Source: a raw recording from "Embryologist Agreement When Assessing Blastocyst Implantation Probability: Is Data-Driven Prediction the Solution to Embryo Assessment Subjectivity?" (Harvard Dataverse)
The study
Embryologists and a data-driven model graded time-lapse videos of embryos for implantation probability, and the deposit also holds morphological scores from three embryologists. The collection has 143 recordings, one embryo each, with no treatment or control groups.

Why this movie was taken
It is one of those 143 recordings, not chosen for any particular event; its grade and outcome are not given. One living human embryo lies in a round microwell of a time-lapse incubator (EmbryoScope-type, inferred from the image layout). Grey is label-free transmitted light at a single focal plane, with no fluorescent marker; the large bright ring is the wall of the well. There are 482 frames about 15 min apart (slightly uneven), from 0.2 to 120.5 h on the instrument's clock; clock zero is not stated (inferred: insemination). Frame 100 = 25.0 h, 200 = 50.0 h, 300 = 75.0 h, 400 = 100.0 h. No stimulus or treatment is recorded; insemination method, culture conditions and pixel size are unknown. The movie was made from a compressed MP4, shrunk to 360 px, with corner labels blanked, fixed contrast and no registration; abrupt whole-field shifts in position, focus or brightness are probably instrumental or from dish handling. Structures out of the focal plane may be missed.

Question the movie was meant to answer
How does this embryo's appearance change over about five days in culture, and when do any changes occur?

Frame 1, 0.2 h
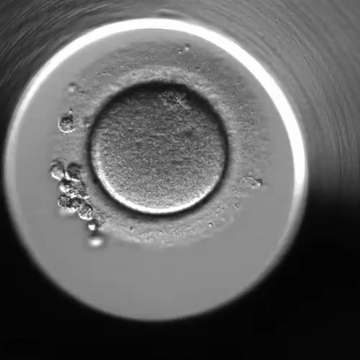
A human egg, probably inseminated very recently if the clock starts there, is still a single round cell. The zona pellucida, the glycoprotein coat that binds sperm and later holds the blastomeres together, forms the broad, finely textured band around it. Small rounded cells clustered on one side of the zona are probably leftover cumulus or corona cells from the follicle. Their scarcity means the egg has been largely stripped, which fits ICSI but does not prove it.

Normally, sperm-triggered calcium oscillations release the egg from metaphase II arrest. It extrudes a second polar body, and two pronuclei form, migrate together and break down before the first mitosis, at roughly a day. Cleavage then divides the large egg without growth, running on maternal mRNA and protein until the embryonic genome takes over around the four- to eight-cell stage. Compaction and blastocyst formation follow by about day five. The recording will show whether and when this embryo reaches those steps.

For now the ooplasm is finely granular and nearly fills the zona, with no pronuclei or cleavage furrow. A coarser patch near the cortex could be a polar body above or below focus, or local cytoplasm, so fertilisation cannot be confirmed here.

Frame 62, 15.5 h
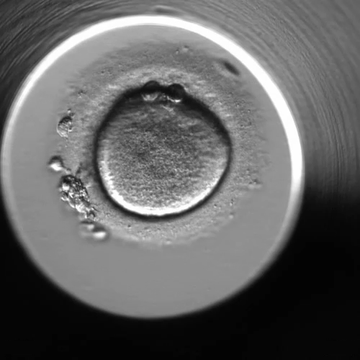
The egg has probably completed meiosis II. Two rounded bodies now sit side by side between its surface and the zona, where at 0.2 h there was only a coarse patch, which was probably first polar body material. The cortex there is already altered at 2.7 h, and two distinct bodies are clear from about 7.7–10.5 h. That early change fits second polar body extrusion, in which an off-centre spindle and a small actomyosin ring discard one chromatid set while sparing the cytoplasm. A fragmented first polar body could look similar, so fertilisation is likely but unproven.

The egg surface gradually flattens beside these bodies, opening a small perivitelline space. From about 8 to 12 h the cytoplasm also reorganises: granules gather centrally, leaving a smoother rim, and their pattern, reshuffled from frame to frame in the first hours, becomes steady. Microtubules drawing organelles toward pronuclei could do this. Yet no pronuclear outline is resolved, although two other embryos in this collection show paired pronuclei plainly at 12.5–15.5 h. Here they may be out of focus, masked by granules or abnormal. No cleavage furrow has formed. The leftover follicular cells shift, and their main cluster tightens, suggesting continued adhesion and contractility or simple deterioration.

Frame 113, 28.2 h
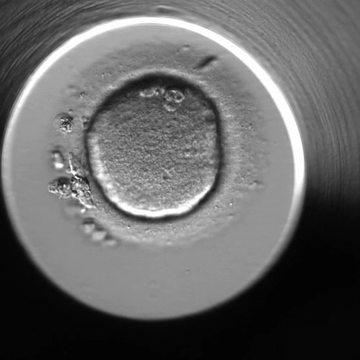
The fertilised egg has probably left its pronuclear stage and is entering its first mitotic division. From 15.5 to 26.2 h it stays one nearly round cell, with a dense granular centre and a smoother rim on one side. Such a cortical halo is known in pronuclear zygotes, where microtubules draw mitochondria and other organelles inward, and its persistence strengthens the case for fertilisation, although I still cannot resolve pronuclei.

Between 26.2 and 28.2 h the cell changes quickly. It lengthens toward the polar bodies, its flanks flatten, and the granules become more even. Pronuclear envelope breakdown, organelle redistribution and spindle-guided changes in cortical tension could produce this together. The bulging surface now overlaps the polar bodies, beside which a small third body, probably a fragment, has become clearer.

No furrow crosses the cell, so cytokinesis is not established. Rotation or a pre-cleavage cortical contraction could also explain the new shape.

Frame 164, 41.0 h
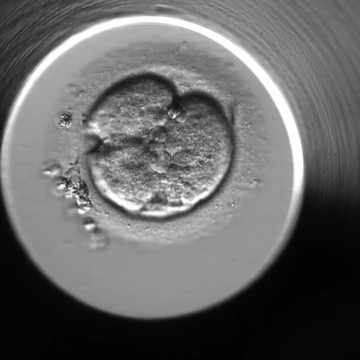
The embryo completes its first cleavage and begins a second round, which confirms the mitotic entry suspected at 28.2 h. It is still undivided at 29.5 h; between 29.7 and 30.0 h a furrow cuts in beside the polar bodies, and the surface becomes ruffled and sheds small rounded bodies. These are probably cytoplasmic fragments, pinched off where the contracting actomyosin cortex is unstable during cytokinesis. Some may still be attached blebs. An extra ridge across the larger lobe is gone by 30.9 h, leaving two blastomeres rather than three. Two other embryos in this collection are already divided at 24.5 h, so this cleavage is late if their clocks share a zero.

By 34.7 h the outlines are smoother and the two blastomeres press together, as expected when cortical tension falls after mitosis. Fragments stay along their boundary, and the arrangement barely changes through 38.7 h. This quiet phase is probably an interphase in which DNA is copied without cell growth, still mainly on maternal supplies.

From 38.7 to 40.7 h the blastomeres round up and the cleft between them deepens, probably as they approach mitosis. By 41.0 h a new furrow splits one of them, giving three cells. The spacing of about 11 h fits a normal second cell cycle. Several fragments now sit centrally, probably carried there as the cells rearranged.

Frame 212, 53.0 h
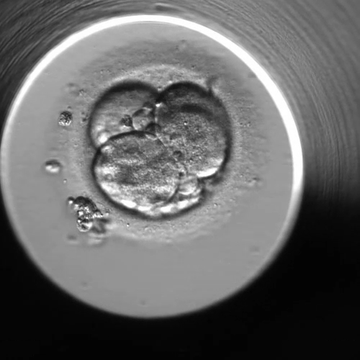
The embryo finishes its second round of cleavage by about 43 h, then rests at roughly the four-cell stage. Between 41.5 and 42.5 h the blastomere still undivided at 41.0 h shortens by about a quarter, and fragments occupy the space it leaves. By 43 h a curved boundary lies within its outline, more distinct from about 47 h. It has probably divided, with one daughter overlapping the other in depth, as in the tetrahedral arrangement common in human embryos. Three cells are clear. The two with complete outlines are about 0.6 of the egg's diameter, as expected for a quarter of its volume each; the small fragments could hardly hold the missing quarter, which also points to a hidden fourth cell.

From 43 to 53 h no new furrow appears. This is probably a long interphase of DNA replication; in other human embryos, the main wave of embryonic transcription begins around the four- to eight-cell stage, but nothing here reports it. A slowed or arrested cycle would look the same so far. Fragments persist in the clefts and basal space, and one becomes smaller and darker by 51–53 h, perhaps degenerating.

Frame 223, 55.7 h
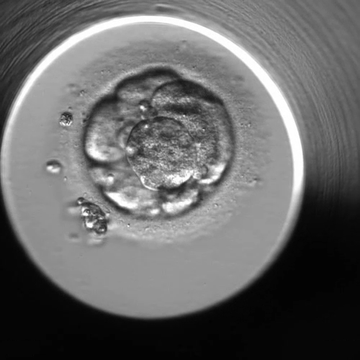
The embryo has resumed cleavage, so the long four-cell pause was interphase, not arrest. Between 53.5 and 53.7 h, one of the two sister blastomeres born at 41.0 h is replaced by a smaller cell and a new dome beside it, best explained by cytokinesis. The arrangement then holds until 55.0 h. By 55.2 h the other sister, the basal blastomere, has become smaller, and by 55.7 h it has shifted centrally over its neighbours, while a paler, partly out-of-focus cell fills the space it left, probably its own daughter. Rearrangement exposing a hidden cell could contribute to either change.

The two sisters' cycles therefore last about 12.7 and 14.2 h, a plausible third cycle. The staggered timing suggests that each blastomere enters mitosis on its own clock. The overlapping pair, from the other two-cell blastomere, shows no clear furrow, so the embryo probably has about six cells. Its fragments are redistributed into new clefts, presumably pushed by the dividing cells. Boundaries remain distinct, so it has not compacted.

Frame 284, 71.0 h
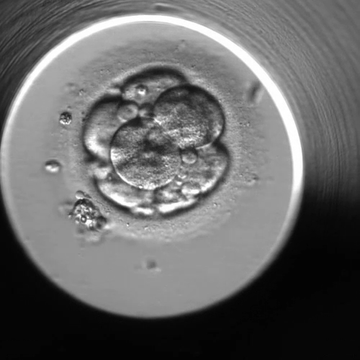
The embryo rapidly completes another part of its third cleavage round, then enters a long pause at roughly the six- to eight-cell stage. The overlapping pair first takes on a single rounded outline by about 56.7 h, perhaps as one cell rounds for mitosis and hides the other. Between 57.7 and 58.0 h this outline gives way to a rounded blastomere and a paler neighbour partly out of focus, most simply by cytokinesis, although rearrangement could contribute. Six cells can be distinguished, and others may lie out of focus. The sharpest ones are about half the egg's diameter, the size expected of an eighth of its volume.

By 60.7 h the two sharpest blastomeres, which barely touched at 58.2 h, overlap broadly. They have probably relaxed after mitosis and adhered or slid across one another. The arrangement then changes little through 71.0 h, with no clear new furrow, probably a lengthy fourth interphase. In other human embryos, major genome activation occurs around this stage, but this movie cannot report transcription. Delayed cycling remains possible. Scalloped outlines and deep clefts show that the embryo has not compacted; persistent rounded fragments still occupy those clefts.

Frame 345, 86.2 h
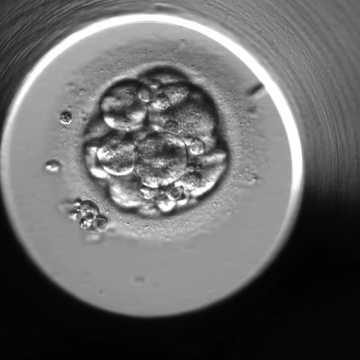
The embryo ends its long pause and enters a fourth round of cleavage, so the six- to eight-cell stage was slow cycling rather than arrest. Through 73.5 h little changes; by 76.0 h the two sharpest blastomeres overlap less and look rounder, so their earlier contact was reversible, not the start of compaction.

Between 77.5 and 78.7 h a broad peripheral blastomere gives way to a smaller round cell and paler material beside it, probably its sister out of focus. At 82.2 h a small pale cell appears at one end of the basal blastomere, whose outline shortens, probably another division. At 85.7 h the central blastomere stretches, and by 86.0 h two round cells lie in its place, best explained by cytokinesis within half an hour.

There are now perhaps nine to twelve cells. The peripheral and central blastomeres took about 24 and 30 h since their own third-round births, twice as long as the previous cycle, possibly reflecting genome activation, checkpoint delay or replication stress. Borders remain distinct and fragments fill the clefts; this embryo has not compacted, whereas many human embryos begin around now.

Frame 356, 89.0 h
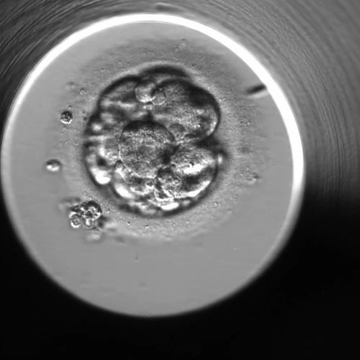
The embryo's blastomeres are rearranging and gaining contact, perhaps the first local step toward compaction, while no clear new division can be followed. From 86.7 to 87.7 h the central blastomere moves across its small neighbour, whose once-complete outline becomes partly hidden, and the gap between the central cell and the cells near it narrows. The rounded peripheral cell alongside also loses its sharp inner border by 88.5–89.0 h. Growing E-cadherin contacts and falling tension at cell–cell interfaces could draw these cells together, as in other compacting embryos, but cells sliding out of focus would also blur borders.

Across the embryo, cells remain distinct. The central blastomere becomes rounder, and two peripheral cells bulge as smooth domes with a deepening cleft between them by 88.5–89.0 h. Mitotic rounding or repacking could explain this. Any compaction is therefore patchy and may reverse, as the contact at 60.7–71.0 h did. Fragments shift within the clefts and remain unincorporated.

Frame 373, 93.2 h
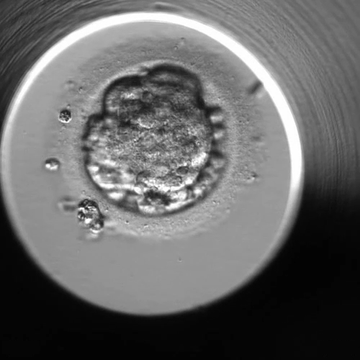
The embryo is compacting into a morula. One peripheral dome first splits by 89.7 h into an inner cell and a smooth, rounded outer one, supporting the mitotic rounding suspected at 89.0 h. The new outer cell then flattens: it still bulges at 90.5 h, but by 91.2–91.7 h it has largely merged into the common outline. Borders between the central and neighbouring cells fade over the same period, so the cells now share a granular mass.

By 92.5–93.2 h this mass has drawn away from the zona on one flank, leaving small rounded bodies, probably fragments, outside it. In other human embryos, rising actomyosin tension at the outer, contact-free surface drives compaction, while E-cadherin anchors the cells together; cells or fragments that fail to join are excluded. Such a mechanism fits here, though the molecules are unseen.

Compaction is incomplete: two domes remain at one end, and the paler opposite region is unresolved. Faded borders mean tight apposition, not cell fusion.

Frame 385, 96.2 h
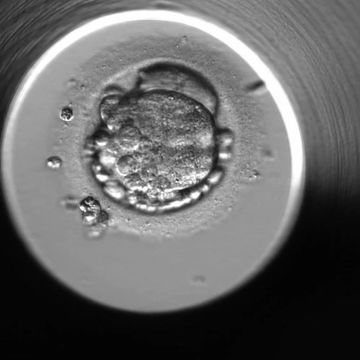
The embryo draws most of its cells into a tightly compacted morula and leaves others outside. Between 93.7 and 94.7 h the scalloped outline of the main mass becomes one smooth curve, as expected when cortical tension at the outer surface overcomes each cell's tendency to stay round. Through 96.2 h the mass keeps pulling inward, widening the space beneath the zona, where excluded fragments line up.

The two remaining domes fare differently. One joins the common outline by 94.7 h, then its edge narrows to small rounded bodies by 95.7–96.2 h, probably material left behind or squeezed out. The other stays as a pale crescent between the mass and the zona. It is probably a blastomere that failed to compact, although a fluid-filled remnant is possible; it lies outside the smooth contour, so I would not call it a blastocoel.

Rounded bodies on the fragment-rich flank become distinct, probably fragments or small excluded cells. Such exclusion can remove abnormal cells in other embryos, but their chromosomes are unknown here.

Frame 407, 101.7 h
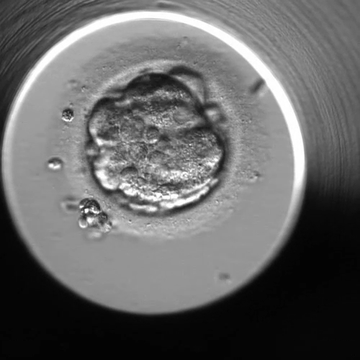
The morula partly reverses its tight compaction and spreads back out, so the smooth ball of 96.2 h was not a stable end state. Through 98.0 h the mass stays smooth but elongates toward the pale crescent. By 99.0 h a deep cleft splits it into two broad lobes, too large to be single cells at this stage if most cells joined the mass. Local loosening of E-cadherin contacts, uneven cortical contraction or outer cells rounding for mitosis could each produce this; no individual division can be followed.

By 100.0 h a smooth rounded cell or fluid-filled bleb bulges on the fragment-rich flank, then merges into a broader outline by 100.7 h. By 101.7 h the cleft is shallower and the mass fills more of the zona, flattening the peripheral fragments. The crescent shrinks, probably covered or squeezed, though collapse is possible. Small round bodies now overlie the centre, but whether they are internalised is unclear. Early fluid uptake might aid the spreading, yet no blastocoel is visible.

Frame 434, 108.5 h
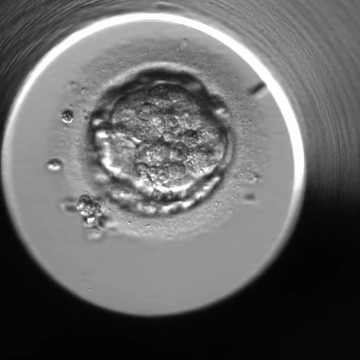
The morula repeatedly loosens and draws together, probably through shifting cortical contractility and cell contacts. Between 101.7 and 102.7 h the mass pulls away from the zona beside the pale crescent, which is exposed again; it was covered or squeezed rather than lost. The cleft between the lobes deepens by 104.0 h, is reduced to a notch by 105.2 h, then spreads diagonally by 106.2 h. Between 106.5 and 106.7 h one dome rounds abruptly out of a lobe as a nearly complete ball, about a third of the egg's diameter and so the size of one cell at this stage. It settles back over about an hour, and by 108.5 h the mass is again one smooth ball. Mitotic rounding of a single outer cell fits that speed and size, although no daughters are resolved and a local loss of adhesion remains possible; the broader clefts need loosening of several contacts.

A pale, sparsely granular compartment becomes distinct on the fragment-rich flank at 106.2–107.2 h and persists, less sharply, at 108.5 h. It may be early fluid accumulation, where Na⁺/K⁺-ATPase draws in water behind tight junctions, but an excluded, swollen or vacuolated blastomere is as likely. Small rounded outlines now fill the mass, either cells or trapped fragments. No definite blastocoel, inner cell mass or trophectoderm is visible yet.

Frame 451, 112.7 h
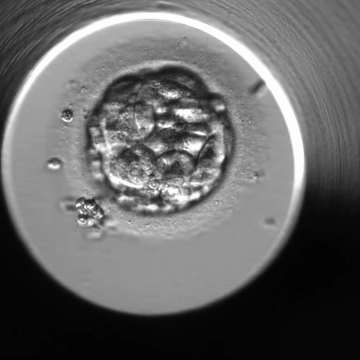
The morula is probably starting to cavitate, turning from a solid ball into an early blastocyst. At 109.2–110.0 h a thin curved boundary and a deepening cleft appear in the granular mass, resembling earlier loosening. Between 110.0 and 111.2 h, however, clear lens-shaped areas with smooth borders open among the cells and the mass spreads toward the zona, narrowing the space beneath it. By 112.7 h clear areas occupy much of the centre, and rounded cells bulge toward them.

In other mammalian embryos, outer cells seal with tight junctions and pump Na⁺ inward; water follows, and small fluid pockets between cells merge into a blastocoel. Several pockets opening together with outward spreading fit this better than contraction alone. Decompaction or swollen, vacuolated cells remain possible, because I see no single continuous cavity, and neither inner cell mass nor trophectoderm can be assigned. The pale compartment noted at 108.5 h is no longer distinct, now overlapped by granular cells, so its nature stays unresolved.

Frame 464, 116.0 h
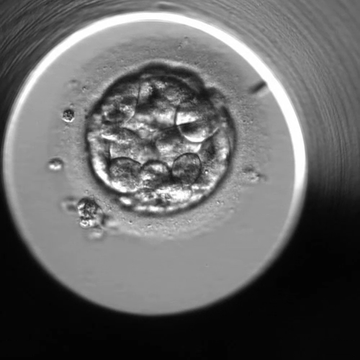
The embryo keeps spreading and opening clear spaces, which supports early cavitation, though it still has no single cavity. On one flank, a curved boundary present at 113.2–113.7 h becomes smooth and nearly circular by 115.0 h and persists at 116.0 h. Its width, about a third of the egg's diameter, its granular interior and its attachment to the outer layer suggest a rounded cell bulging into the fluid, perhaps preparing to divide; a fluid pocket or vacuole with other cells overlapping it is less likely.

Cells lining the spaces probably also divide. Two broad basal domes hold through 114.7 h, then three smaller ones appear by 115.0 h, and three rounded cells are distinct by 116.0 h. Cytokinesis of one dome explains this best, although a cell moving into focus could contribute. On the opposite flank from the circular cell, a large cell at 114.7 h also gives way to smaller outlines by 115.2 h.

Meanwhile the mass fills the gap along the fragment-lined flank by 115.5–116.0 h. Fluid pressure or relaxed outer cells could drive this. The zona shows no clear stretching or thinning, so any pressure is probably still modest. No inner cell mass or continuous trophectoderm is identifiable.

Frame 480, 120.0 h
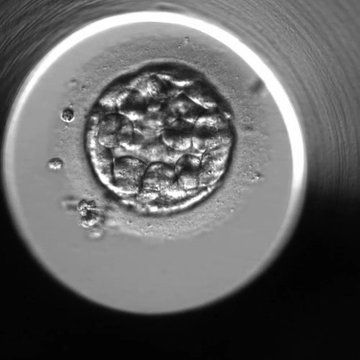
The embryo is probably becoming an early blastocyst, its outer cells pressed outward around an irregular, fluid-filled interior, while several of them divide. The circular cell looks granular and widens by 117.7 h; at 118.0 h a cleft splits it into two rounded halves, best explained by cytokinesis. Another large round cell nearer the former pale crescent gives way to smaller outlines by 118.5 h, probably by division too. The basal domes persist and broaden, with another cell alongside. A pale space persists above them, and by 120.0 h rounded cells line much of it.

The outer contour stays notched, around bright bodies beside the place where the excluded crescent lay, through 119.2 h. It then becomes smooth and nearly circular by 120.0 h, with those bodies flattened or hidden. Fluid pressure behind an increasingly sealed outer layer could do this quickly, although cell relaxation or spreading could contribute. The embryo is only about as wide as it was just after first cleavage, so it refills its zona rather than stretching it. No inner cell mass can be separated from the bulging wall cells, and a continuous trophectoderm is unproven. Two other embryos in this collection already hold large cavities at about 118 h, so cavitation here looks slow.

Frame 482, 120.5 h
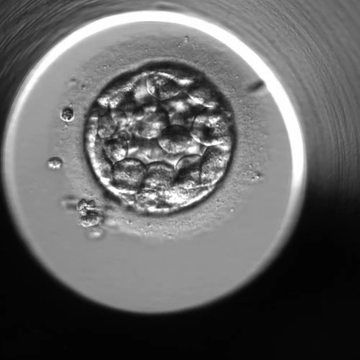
The embryo ends the recording still remodelling, probably as an early cavitating blastocyst whose cells have not settled into a flat trophectoderm. On the flank away from the former pale crescent, beside the pale space, a large rounded cell at 120.0 h widens into two lobes by 120.2 h. By 120.5 h at least two smaller, separated cells lie there. Cytokinesis is the likeliest cause, although repacking or a slight focus change could contribute.

Meanwhile the rounded central cell bulges further into the space, and another cell becomes distinct beside it. These cells encroach on the space while the outer outline stays nearly constant, so this half hour shows internal rearrangement rather than further expansion. Four domes now line the basal side, consistent with cells bordering fluid, but their plump shape suggests little stretching by blastocoel pressure.

The zona remains thick. No compact inner cell mass is identifiable, and a sealed epithelium is unproven. This embryo has cleaved, compacted, loosened and probably begun cavitating by about day five; its implantation potential cannot be read from this ending.

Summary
This human embryo divides a large egg into smaller cells, then uses adhesion, cortical tension and probably fluid transport to shape them. It stayed one cell until about 29.5 h; two bodies beside it by 7.7–10.5 h suggest completed meiosis. I never resolved pronuclei, although granules gathered centrally from about 8–12 h and dispersed by about 28 h. First cleavage, at 29.7–30.2 h, shed probable fragments. A second round at 40.7–43 h gave about four cells, and a third at 53.5–58.0 h gave six to eight. After a long pause, division resumed at 77.5–86.0 h.

Cells drew together from about 89 h and formed a smooth morula by 94.7–96.2 h, leaving fragments and a pale crescent outside. In other embryos, E-cadherin and actomyosin drive this step. The morula then loosened and re-tightened until 108.5 h. Clear spaces opened at 110–112.7 h, probably early cavitation, and cells lining them kept dividing. By 120.5 h plump cells surrounded an irregular interior within a still thick zona, in an embryo no wider than it was just after first cleavage.

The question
The movie answers this partly. It shows clearly that the embryo changes from one cell (0.2 h) to roughly four (53.0 h), to many distinct blastomeres (89.0 h), to a rounded, compacted mass (108.5 h), and then to rounded cells around pale spaces (120.5 h). Frames at 29.7–30.2, 40.7–43, 53.5–58.0 and 77.5–86.0 h bracket the cleavage rounds; 91–96 h shows compaction and 110–112.7 h probable cavitation onset.

Exact cell counts, fertilisation and blastocyst identity remain uncertain, because one focal plane hides cells and no single cavity, inner cell mass or sealed trophectoderm is resolved. Two other embryos in this collection showed paired pronuclei, had divided by 24.5 h and held large cavities by about 118 h, so this one looks slow. Timings assume that clock zero is insemination, and a few embryos cannot show what is typical.

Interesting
1. The morula loosened after compacting: it was smooth at 96.2 h, cleft at 99.0 h and smooth again at 108.5 h. This is common: about 60% of morulae in one time-lapse series loosened and re-compacted, over a quarter of these in association with cell division [PMC9883889]. Here one outer cell rounded up abruptly at 106.7 h, as if for mitosis, but the broad clefts may reflect fluctuating contractility or junctions. I am confident of the shape changes, but not their cause. Imaging membrane, DNA and myosin markers in 3D, in consented research embryos, would separate these.

2. Small bodies appeared around first cleavage, persisted in clefts and partly lay outside the morula. They may be unstable cortex shed during cytokinesis and later excluded. Exclusion is fairly clear for some, though others may have been internalised. Membrane and DNA labelling would distinguish fragments from small cells; sequencing would test for abnormal chromosomes.

3. Division slowed at six to eight cells. Two blastomeres that could be followed took about 13–14 h over their third cycle from the same parent, but their daughters took about 24 and 30 h over the next. Genome activation, checkpoint delay or replication stress could explain this. Confidence is moderate, since other cells are hidden. Multi-plane imaging, with DNA-synthesis, DNA-damage and nascent-RNA assays on comparable embryos, would test it.

